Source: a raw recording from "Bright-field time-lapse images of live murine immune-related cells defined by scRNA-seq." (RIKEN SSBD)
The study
The depositors filmed single live mouse cells, then isolated each one with an automated cell picker and profiled it by single-cell RNA sequencing, which gave the cell its type. One set covers three cell lines (T cell, leukemia, hematopoietic progenitor); the other covers primary blood cells (CD4+ T, CD8+ T and B cells).

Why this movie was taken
It is one recording of many, made to pair label-free images with sequencing-defined types, and was not chosen for any event. This cell was assigned to the T cell line; the three lines were apparently imaged as a mixture (inferred from the file name). Greyscale bright field, 20x objective, one focal plane; brightness is optical contrast and depends on focus, and there is no fluorescent marker. 30 frames, 1 min apart, 0 to 29 min. The field is 32 x 32 µm, enlarged 4x from 100 x 100 pixels (0.08 µm per pixel as shown), so fine detail is limited. The crop appears re-centred on the cell in each frame, so travel cannot be read. No treatment or control is recorded; medium, temperature and substrate are unknown.

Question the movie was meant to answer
What do the shape, outline and internal texture of a live cell of this type look like in bright field, and do they change over 29 min?

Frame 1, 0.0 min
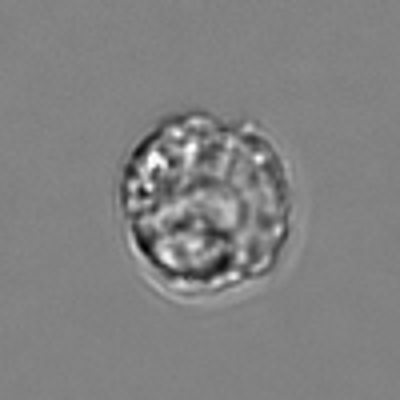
This is a single mouse T-lineage cell from a proliferating line, identified only afterwards by its RNA. Lymphoid cells of this kind normally carry a large nucleus in a fairly thin cytoplasm with mitochondria, vesicles and sometimes lipid droplets. An actomyosin cortex under the membrane holds the cell round and, when locally active or detached, throws out ruffles, microvilli or blebs. With no stimulus recorded, the recording probes resting behaviour: how much the outline and interior remodel over half an hour.

At the start the cell is rounded and apparently unpolarised, with no uropod or leading edge, as expected for a lymphocyte in suspension or only weakly attached. At about 13–14 µm across it is much larger than a resting primary T cell, which fits a growing, cycling line. Its continuous, sharp border suggests an intact membrane, and small bumps along the margin are probably ruffles or short blebs raised by the cortex. Highly refractile granules cluster on one flank, probably vesicles or lipid droplets. A smoother, arc-bounded central region may be part of the nucleus, while the dark-edged rounded compartment beside it could be a nuclear lobe, a large vacuole or a surface fold; one focal plane cannot separate these.

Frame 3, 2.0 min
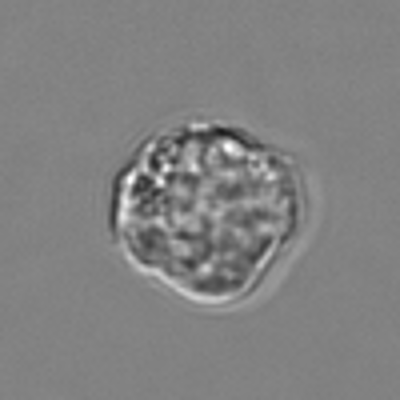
The cell is reshaping its surface on a one-minute scale, so its cortex is active even without a recorded stimulus. The rounded margin first raises short, ragged projections on two sides, then by 2 min settles into an angular outline with straight facets, a shallow indentation and a broad blunt bulge between them. Overall size changes little, which favours redistribution of cortical tension and cytoplasm over swelling. Probably actomyosin contracts in some stretches while weaker ones yield or extend by actin polymerisation. With no narrow tail or sustained front, this is not yet migratory polarity.

The dark-edged compartment is already unrecognisable at 1 min, so a surface fold or bleb lying over the cell now seems likelier than a stable nuclear lobe, although cell rotation or a focus shift could also hide it. The granules stay on the same flank, which argues against a large in-plane rotation; their lower brightness at 2 min may reflect a change of depth rather than loss.

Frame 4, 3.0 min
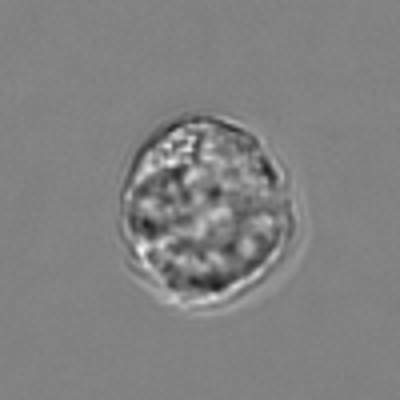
The cell has rounded up again within a minute, so the faceted shape was a transient cortical state and not the start of polarity. The straight facets and shallow indentation give way to a smoother, slightly oval contour. It is a little narrower one way and longer the other, with about the same projected area, as expected if cortical tension evens out and cytoplasm redistributes without a volume change.

A thin, granule-free crescent lies outside the granular interior on one side. A pale band already bordered that side from the start, before the indentation formed, so it is more likely an optical halo or out-of-focus edge than a bleb or ruffle newly raised where the indentation was.

The refractile granules on the original flank now appear bright and packed into a peripheral cap with a curved inner border. They may be vesicles or lipid droplets wedged between a large nucleus and the membrane. Their return to brightness supports the earlier reading that they had changed depth and were not lost, although cell tilt could contribute.

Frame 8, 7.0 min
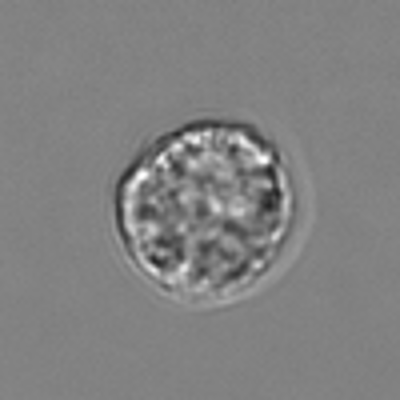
The cortex goes through another round of deformation and recovery, so the shape changes recur without building into polarity. At 4 min the granule-bearing flank pushes out a broad, blunt bulge; a minute later it has flattened and the opposite pole is drawn to a blunt point. By 6 min that point is gone and straight facets remain, and by 7 min the cell is nearly round, with similar projected area. Shifting patches of actomyosin contraction, with local yielding or actin-driven protrusion, would explain this; the lack of a lasting front suggests the patches do not reinforce one another.

The pale crescent stays on the same side throughout while the neighbouring margin reshapes, as an optical halo or out-of-focus edge would. In other cells a bleb is typically retracted in 1–2 min (PMC4632591), so a single lasting bleb is unlikely.

The refractile granules stay clustered through 6 min, but at 7 min bright spots line much of the margin instead. The granules may have spread around the nucleus, though cell rolling or a focus shift could expose a different layer.

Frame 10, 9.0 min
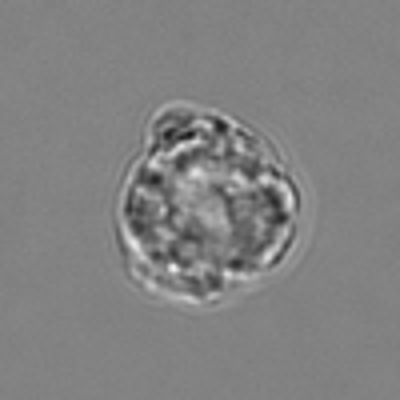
The cortex has now yielded at two roughly opposite places, giving the strongest deformation so far. At 8 min the cell is only oval, with one flattened, slightly dented side; by 9 min a rounded lobe about 4–5 µm wide stands out there, more than 1 µm beyond the mean outline, and a shallower, granular lobe bulges from the opposite margin. Curved bright lines run across the base of each, probably where the cortex or the edge of the main body still holds its shape. A third, lower bulge begins on a flank between them, below a shallow step in the margin.

The smooth, round lobe fits a bleb: actomyosin pressure pushes cytoplasm through a weakened or detached stretch of cortex. Dark texture at its base suggests that organelles have entered too, though an actin-rich lobe or fold would look similar. It supports the earlier idea that the compartment seen at the start was a bleb or fold. Several lobes at once do not make a single leading edge. Blebbing also occurs in early apoptosis, so whether the lobes retract will matter; the main body has not visibly shrunk.

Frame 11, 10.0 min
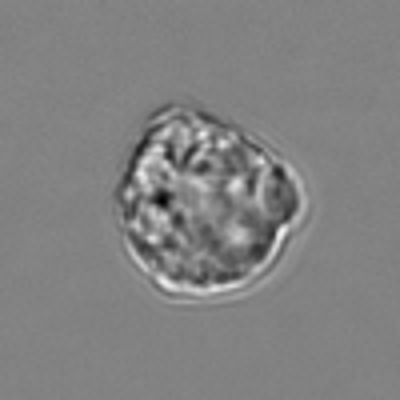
The cell has begun to take back the rounded lobe and enlarges the low bulge on the flank beside it, so its cortex gives way at shifting, overlapping sites. The rounded lobe has lost its neck and become a blunt, granular shoulder, but this still stands about 1 µm beyond the mean outline, so its recovery is incomplete after a minute. The granular lobe opposite it has merged into a smooth arc. On the flank that was already slightly raised, a lobe about 4–5 µm across now bulges modestly, with a curved bright line at its base and a notch on one side.

Its even, granule-poor interior fits a bleb: pressure probably drives cytosol through a weakened cortical patch, while actin and myosin reassemble under older blebs and pull them in. Because this flank was already bulging, a whole-cell roll carrying a lobe round is not needed, though out-of-plane tilt could contribute. Dark creases beneath the former lobe may be folded membrane.

This retraction, with no visible shrinkage, favours reversible blebbing, but early apoptotic blebs can also retract, so this does not settle viability.

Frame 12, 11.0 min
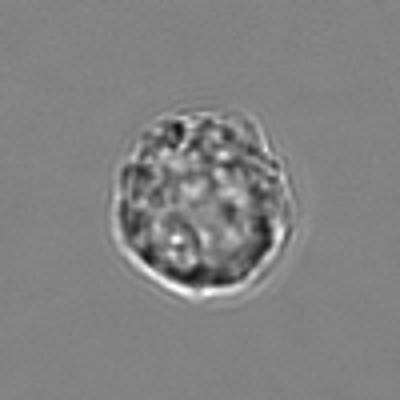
The cell has pulled its flank lobe back within a minute and finished taking in the blunt shoulder left by the rounded lobe of 9 min, which therefore took about two minutes to disappear. Meanwhile a low bulge has risen on the neighbouring, previously straight margin, so cortical weakness keeps shifting. Where the lobe stood, the flank is now nearly continuous with the body. The new bulge has a thin edge and a fairly clear interior, and fine parallel lines run inward from the notch at its base, probably folded membrane or reassembled cortex. Because the two sites adjoin, one bleb may have travelled around the margin as its trailing side was resealed by actin. One-minute sampling cannot separate this from a fresh bleb or a slight cell roll.

Inside, a curved dark border about 3–4 µm across now encloses bright granules near the opposite margin. It could be a lobe viewed face-on, a vacuole or a nuclear contour newly in focus. Projected area is about the same, and repeated quick recovery still favours reversible blebbing, without proving viability.

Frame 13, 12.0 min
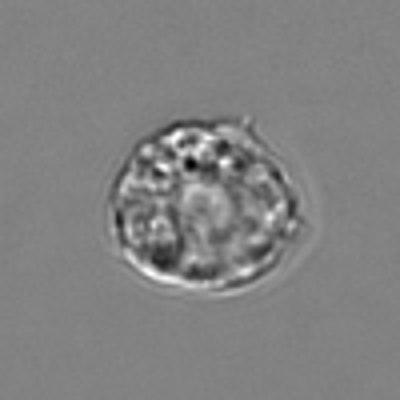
The cell has drawn in the low bulge from 11 min, so another cortical deformation has reversed within a minute. A nearly straight facet now replaces the curved flank, with a thin spike at one end and a small blunt knob near the other, each only about 1 µm long. They may be membrane gathered as the bleb shrank, or short actin-supported projections such as microvilli or retraction fibres; two neighbouring anchored points with taut cortex between them would explain the facet. The body becomes slightly wider along one axis and shorter along the other, with little change in area, and still has no sustained front.

The curved border around granules persists on the same side, slightly displaced, which makes a short-lived lobe seen face-on less likely than a vacuole or nuclear contour. Granules show strongly beneath the opposite margin, and a smoother oval area, possibly nuclear, lies centrally. The margin's changed contrast suggests a focus shift, so these granules need not have moved there.

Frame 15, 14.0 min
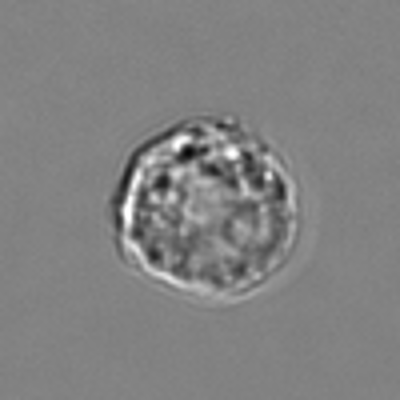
The cell has relaxed its taut flank and rounded up again, another recovery from local cortical deformation without polarity. By 13 min the straight facet between spike and knob has filled out into a curved, slightly bumpy margin, while a shallow, uneven dent appears on a neighbouring stretch. By 14 min that dent is smoothed and the cell is nearly round, with similar area. The knob is gone and the spike is reduced to a short stub, as expected if membrane is reabsorbed or its actin core disassembles. New, mild facets on the opposite side suggest that tension has shifted there, probably through actomyosin contraction.

Refractile granules stay beneath the same margin throughout, around a smoother central area that is probably nucleus, so a large in-plane roll is unlikely. The curved border around granules is lost by 13 min, which weakens my reading of a stable vacuole or nuclear contour. A faint ring on the other flank at 14 min may be a different compartment or layer, since focus also changes.

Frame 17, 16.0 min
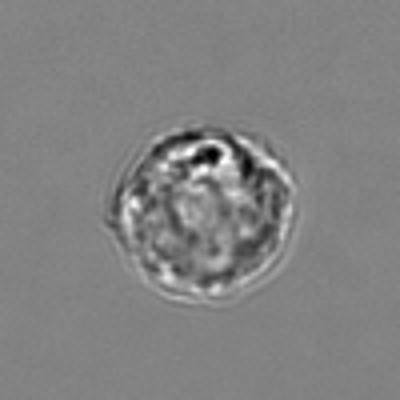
The cortex folds inward at two nearly opposite places and then releases within a minute, another reversible deformation. At 15 min a shallow notch dents the margin beside the refractile granules and a smaller one nicks the far side, making the cell broader and two-lobed. By 16 min both have filled out into a nearly round body of similar area. Local actomyosin contraction probably drew the margin in, although two neighbouring bulges could leave the same notches. Cytokinesis is unlikely: the cell never elongates, and the notches vanish instead of deepening.

The facet and blunt corner now near the former upper notch may be cortex still under tension, while a short spike on another flank resembles the earlier stub.

A strongly refractile structure stays beneath the granule-bearing margin and is outlined by a curved bright band at 16 min; it may be a granule cluster, vacuole or membrane fold. The smoother central area, about 5–6 µm across, persists throughout, which strengthens the nuclear reading without proving it.

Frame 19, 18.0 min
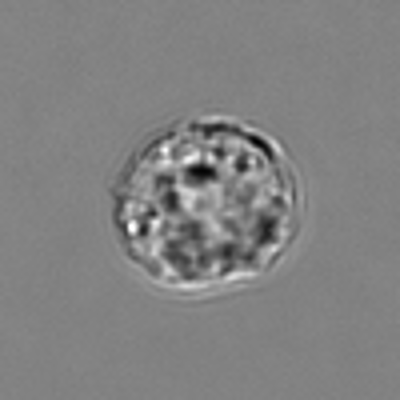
The cortex yields along the formerly taut facet and then recovers, while a flat stretch forms elsewhere. By 17 min the facet has swelled into a granular, rounded shoulder, leaving a shallow notch between it and the granule-bearing margin; by 18 min both have merged into one smooth arc. Stored tension probably gave way there, and actomyosin then evened out the surface. The opposite margin flattens at 17 min and is slightly dented at 18 min, consistent with contraction shifting around the cell. Projected area stays similar, with no lasting front.

The dark refractile structure, about 2 µm below the membrane until 17 min, lies roughly 4 µm in by 18 min and has lost its bright curved band. That makes a surface-bound fold less likely than a granule cluster or vacuole pushed inward by flowing cytoplasm, though the cell may have rolled out of plane. The smoother central area is now mottled and poorly bounded. Because granules brighten on another flank as well, focus or tilt may explain this, so I would not read it as nuclear breakdown.

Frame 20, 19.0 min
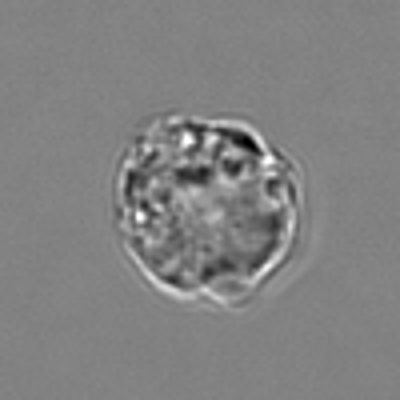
The cell has pushed out a small bleb where its margin was flat and slightly dented a minute ago, so a stretch I read as contracting has now given way. The lobe is about 4 µm wide and under 2 µm high. It is clear and free of granules, and a curved line across its base probably marks the cortex or main-body edge that the membrane has lifted from. Contraction may have torn the membrane from the cortex there, letting pressure drive cytosol in, though a thin ruffle could look similar.

The margin also gains a notch beside the dark peripheral crescent, with a low shoulder next to it, probably another local pull on the cortex. Projected area stays similar.

Inside, the granules keep their flank positions and the dark refractile structure stays about 4 µm deep but looks weaker and uneven. The central region is again smooth and finely textured, which supports attributing its earlier mottling to focus or tilt and not nuclear breakdown.

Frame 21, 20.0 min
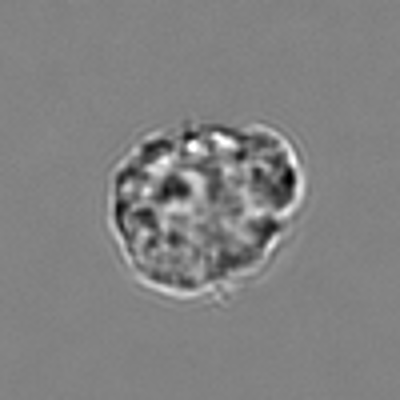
The cell has withdrawn its small clear bleb within a minute and pushed out a much broader lobe near the low shoulder beside the notch, so pressure is again relieved at a different site. Its interior has also turned by roughly 30–40° in the focal plane, carrying the dark refractile structure round toward one flank. The new lobe spans about 7 µm, with a sharp cleft at one end, and still lies well away from the old bleb even if the whole cell turned. Contraction between cleft and bleb site may have driven cytoplasm into the yielding shoulder. Unlike the clear bleb, this lobe is granular and dark-edged, so organelles have probably entered it, although a surface fold could look similar. Projected area changes little, and one lobe does not yet make a stable front.

A ragged tuft about 1 µm long stands where the bleb was. If only the interior turned, it is probably membrane gathered as actin and myosin rebuilt the cortex; if the surface turned too, the tuft lies several micrometres from the old bleb and may be unrelated.

The dark structure looks more compact and partly ringed by a bright arc, still about 4 µm deep. The centre is mottled again; rotation, focus or tilt can explain that.

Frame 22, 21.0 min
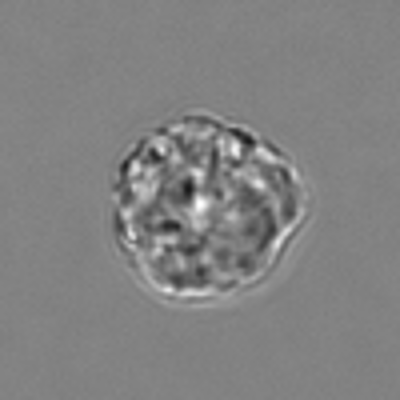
The cell is drawing its broad lobe back in, and as with the rounded lobe of 9 min the recovery is incomplete after a minute. The lobe has shrunk to a blunt corner, and the sharp cleft has opened into a shallow concave facet. A curved line now separates a thin crescent at the corner, about 2 µm deep, from the main body. It is probably cortex rebuilding across the lobe's base, or the edge of the main body beneath a fold. The crescent has few distinct granules, so organelles either moved back or, as I now think possible, the lobe's dark texture was largely folded membrane.

The ragged tuft has gone, and the margin opposite it has risen into a low, rounded bulge, so pressure is probably being relieved there. The body is rounder and shows no shrinkage, which keeps reversible blebbing favoured.

The dark refractile structure is smaller, with a bright spot beside it, and a thin dark crease runs inward from near the new bulge. With the whole interior retextured, tilt or focus could explain both.

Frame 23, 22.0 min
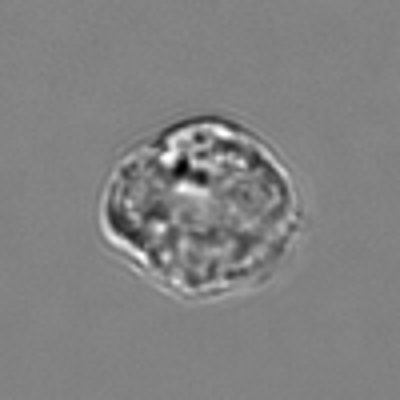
The cell has finished taking in the broad lobe's remaining corner, so that retraction took about two minutes, like that of the rounded lobe of 9 min. A smooth arc replaces the corner, and the concave facet beside it has filled out, leaving a faint, ragged edge with a small speck, perhaps gathered membrane. Meanwhile the opposite flank pushes out a blunt shoulder above a newly straight, slightly concave facet. Actomyosin contraction along that facet probably drives cytoplasm into the neighbouring, weaker cortex. Projected area stays similar and the protruding side has switched, again without a sustained front.

The low bulge has broadened into a granular cap ending at a notch. From the notch, a bright line runs inward to the dark refractile structure, now strong and paired above a bright band, still about 4 µm deep. Its return favours focus or tilt over real shrinkage at 21 min. Because it now seems continuous with the notch, I should reopen the membrane-fold reading, alongside a granule cluster or vacuole. The smoother region below it is probably nucleus.

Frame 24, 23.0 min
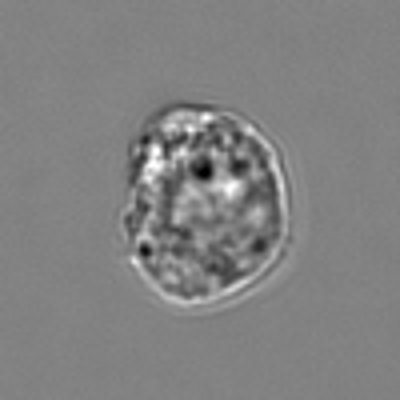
The cell has pulled in its blunt shoulder within a minute and redistributed its cytoplasm, so its long axis has turned by roughly a right angle. It narrows from about 15–16 to 13 µm across the retracted flank and lengthens to about 16 µm the other way, with no measurable change in projected area. The retracted flank is now flattened and ragged, with small knobs about 1 µm long, while the opposite margin is smooth and rounded. Actomyosin probably contracted beneath that flank and left surplus membrane in folds. A whole-cell roll could contribute, since the interior is also rearranged.

The notch and its inward bright line are gone, yet a compact dark body about 1.5–2 µm wide remains some 5 µm deep, with a fainter one beside it. This weakens the membrane-fold reading I reopened at 22 min and favours granules, vacuoles or lipid droplets. Smaller dark round spots near both flanks may be similar bodies brought into focus, so they need not be newly formed.

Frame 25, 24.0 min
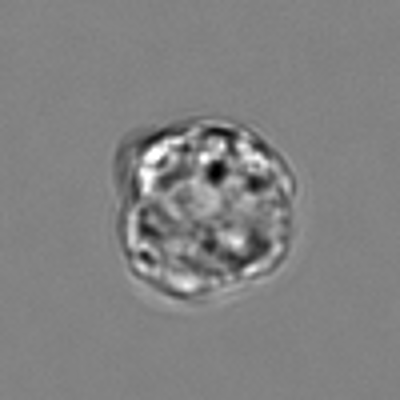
The cell has shortened along the axis it stretched a minute ago, from about 16 to 14.5 µm, and widened by about 1 µm across it, so the elongation was another transient cortical state. The ragged, knobbed flank is now mostly smooth, probably because the returning cytoplasm took up slack membrane and rebuilt cortex evened the surface. Next to it, at the granule-rich shoulder, a faint granule-free crescent up to about 2 µm deep lies outside a sharp inner border. This fits a thin bleb or ruffle, with the granules held back by the cortex, although out-of-focus membrane could look similar. A lower, thin-edged bulge rises on the opposite shoulder, and the margin below it is faceted, so there is still no single front.

The compact dark body and its fainter partner persist about 3 µm apart and have turned together with the rest of the interior by about 25–30° in the focal plane, while a third spot stays near the smoothed flank. This strengthens the reading of discrete granules, vacuoles or lipid droplets carried by a modest rotation of the cell or its contents, and argues against a large out-of-plane roll in this minute.

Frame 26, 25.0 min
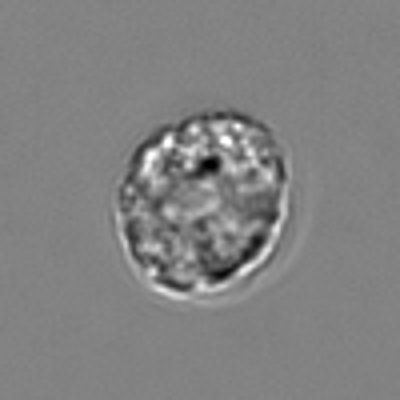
The cell has taken in both shallow protrusions within a minute and settled into a smooth, tilted oval, about 13.5 by 15.5 µm, with similar projected area. The granule-free crescent at the granule-rich shoulder is gone, leaving only a shallow nick nearby, and the thin-edged bulge on the opposite shoulder and the facet below it have merged into one even arc. This fits actin and myosin rebuilding the cortex under a thin bleb or ruffle and smoothing the surface, though the oval form suggests that tension is still uneven around the cell. The margin's contrast has also changed, however, so a focus shift could have hidden an out-of-focus crescent.

The compact dark body persists about 4 µm deep, less than 1 µm from its former place and now drawn out to one side, perhaps because a second granule lies against it. Its partner and the third spot are no longer distinct, probably lying out of focus; that weakens my picture of three bodies being carried together. The smoother, probably nuclear, centre remains, and the cell shows neither shrinkage nor a lasting front.

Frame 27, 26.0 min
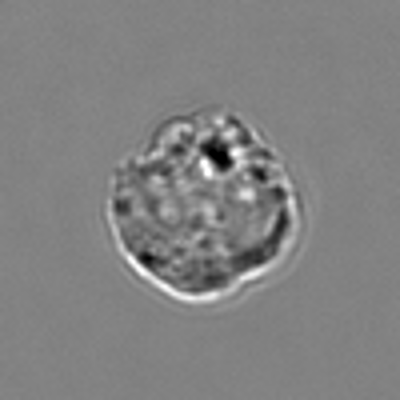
The cell's cortex loses its even tension within a minute: the smooth oval becomes a broad body with a narrower, granular cap. The shoulder of the granule-bearing margin steps inward, and beside the step a thin-edged, rounded lobe about 3–4 µm wide bulges out, while the cap's other side slopes down as a bumpy facet. The body behind the cap broadens from about 13.5 to 15 µm, and a shallow dent appears on the far margin. Actomyosin contraction around the cap probably pushes cytoplasm into the body and, through weakened cortex, into the small lobe, which resembles a bleb. Projected area changes little, and the cap is not yet a sustained front.

The compact dark body now looks larger, about 3 by 1.5 µm, and has moved 1–2 µm outward toward the cap margin, flanked by bright spots. Two granules or vacuoles pressed together would explain this, but the bright flank granules have dimmed and the interior looks smoother, so focus or tilt probably contributes; growth or fusion need not be invoked.

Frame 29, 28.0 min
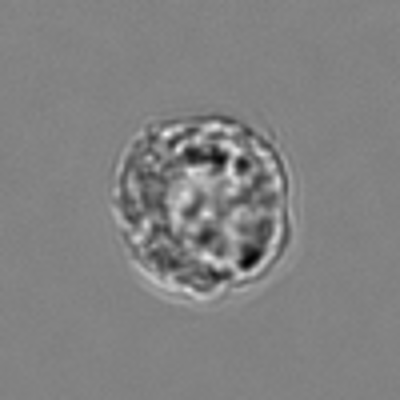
The cell takes back its granular cap within two minutes, so this deformation also fails to develop into polarity. By 27 min the small lobe beside the cap is gone, leaving a ragged slope, while the cap's other shoulder raises a clear, thin-edged lobe about 3 µm wide. The body beyond is angular, with small knobs on one flank. This fits pressure venting through a new weak patch as actomyosin seals the previous one. By 28 min the lobe, knobs and most facets have merged into a nearly round body, about 14 µm across, with no measurable change in projected area. A shallow notch and an adjoining thin clear rim, perhaps a low bleb or ruffle, remain on the far side.

The enlarged dark body fades at 27 min, then reappears near the same place as two touching spots with a third alongside. This supports closely packed granules, vacuoles or droplets over fusion. Another dark body near the rim may have come into focus, since the interior contrast also changed.

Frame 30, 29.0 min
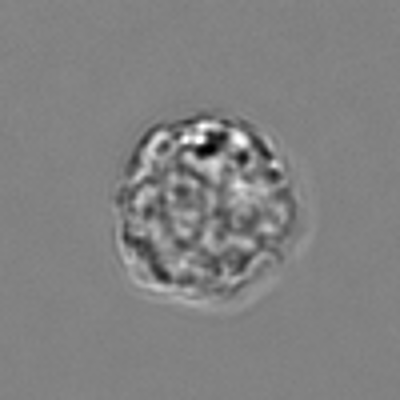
The cell ends the recording still remodelling its cortex: the notch on the far margin has opened into a ragged, slightly concave facet. A faint, granule-free crescent lies outside it, and another thin clear rim borders the adjoining flank outside a dark inner edge. The inner rim could be a thin bleb or ruffle beyond a contracting cortex. The outer crescent lies where a pale band has bordered the cell since the start, so it is probably an optical halo or out-of-focus edge. Projected area is unchanged within a few per cent, so there is no sign of shrinkage.

The two touching dark spots now form one oblique body about 1 µm nearer the membrane, while the third barely moves, which fits packed granules, vacuoles or droplets shifting locally. The dark body near the rim is gone, probably out of focus.

Over 29 min, the cell shows recurrent, mostly reversible deformation without lasting polarity, division or progressive shrinkage. This favours a live, active cortex, though viability is not proved.

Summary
This cell from a mouse T-cell line stays rounded, probably because membrane and actomyosin cortex resist internal pressure. Where the balance fails locally, the surface bulges; contraction and cortical repair then probably restore it. It starts as a bumpy, nearly round body about 13–14 µm across, becomes angular at 2 min and rounds up at 3 min. Opposed lobes stand out at 9 min; one merges by 10 min, while the other shrinks to a shoulder and is gone by 11 min. A granule-poor flank lobe, already rising at 9 min, peaks at 10 min and is gone by 11 min. Notches at 15 min release by 16 min. A clear bleb at 19 min is withdrawn as a broad granular lobe forms at another site at 20 min, while the interior turns by 30–40°; that lobe takes about two minutes to withdraw. The cell elongates at 23 min, shortens by 24 min, is a smooth oval at 25 min, forms a cap at 26 min, rounds up by 28 min and ends faceted. Projected area stays within a few per cent and no front lasts. Refractile bodies persist inside, while other texture changes with focus, tilt or movement.

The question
Partly answered. The outline is answered well: this cell is rounded but continually reshaped, with lobes, facets and notches that usually last one or two minutes (2–3, 9–12, 15–16, 19–22 and 26–28 min). Beyond its mean roundness, the traced outline in one frame hardly predicts the next (mean correlation about 0.07). Its interior is granular, with refractile bodies near the margin, most consistently a dark body beneath one side from about 14 to 29 min, and a smoother, probably nuclear centre that is often hard to outline. Texture clearly changes, but one focal plane cannot separate organelle movement from tilt or defocus. Three other cells of this line in the same dataset are also rounded, 14–16 µm across and shallowly faceted, but keep more of their outline from minute to minute (correlation about 0.3–0.5); one leukemia cell polarised with long thin protrusions, and one progenitor was smaller, about 11 µm. Roundness and faceting may therefore be typical, and this cell's fast reshaping unusual, but so few cells, at differing focus and in unrecorded conditions, cannot establish it. Viability is not proved.

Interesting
1. Dented or straight margins carry outward lobes a minute later at 8–9, 10–11 and 18–19 min. Contraction may rupture or detach the cortex, or concavity itself may help membrane peel off, as in Dictyostelium (PMC5532237). Confidence is low: across all frames the deepest dent was followed by an outward bulge no more often than other stretches (6 of 29). Imaging F-actin, myosin II and membrane every few seconds, with and without blebbistatin, would test the order.

2. The granule-poor lobe at 10 min and clear bleb at 19 min are withdrawn within a minute, whereas the granular lobes first seen at 9 and 20 min take about two; another, shallower granular lobe at 9 min merged within one. Lobe size, organelle entry or membrane folding may set recovery time. All fit the 1–2 min retraction described in other cells (PMC4632591), and one-minute sampling is coarse. Confidence is low; many lobes should be timed in three dimensions with membrane and organelle markers.

3. A dark refractile body stays on one side from about 14 to 29 min despite repeated deformation, swinging away at 20–21 min, when the interior turns, and then returning. It may be droplets or vesicles held by the nucleus or microtubules. Persistence is moderately secure, although it is faint at 21 and 27 min; identity and tethering are guesses. Lipid-droplet, lysosome, nuclear and centrosome markers, then nocodazole, would test this.

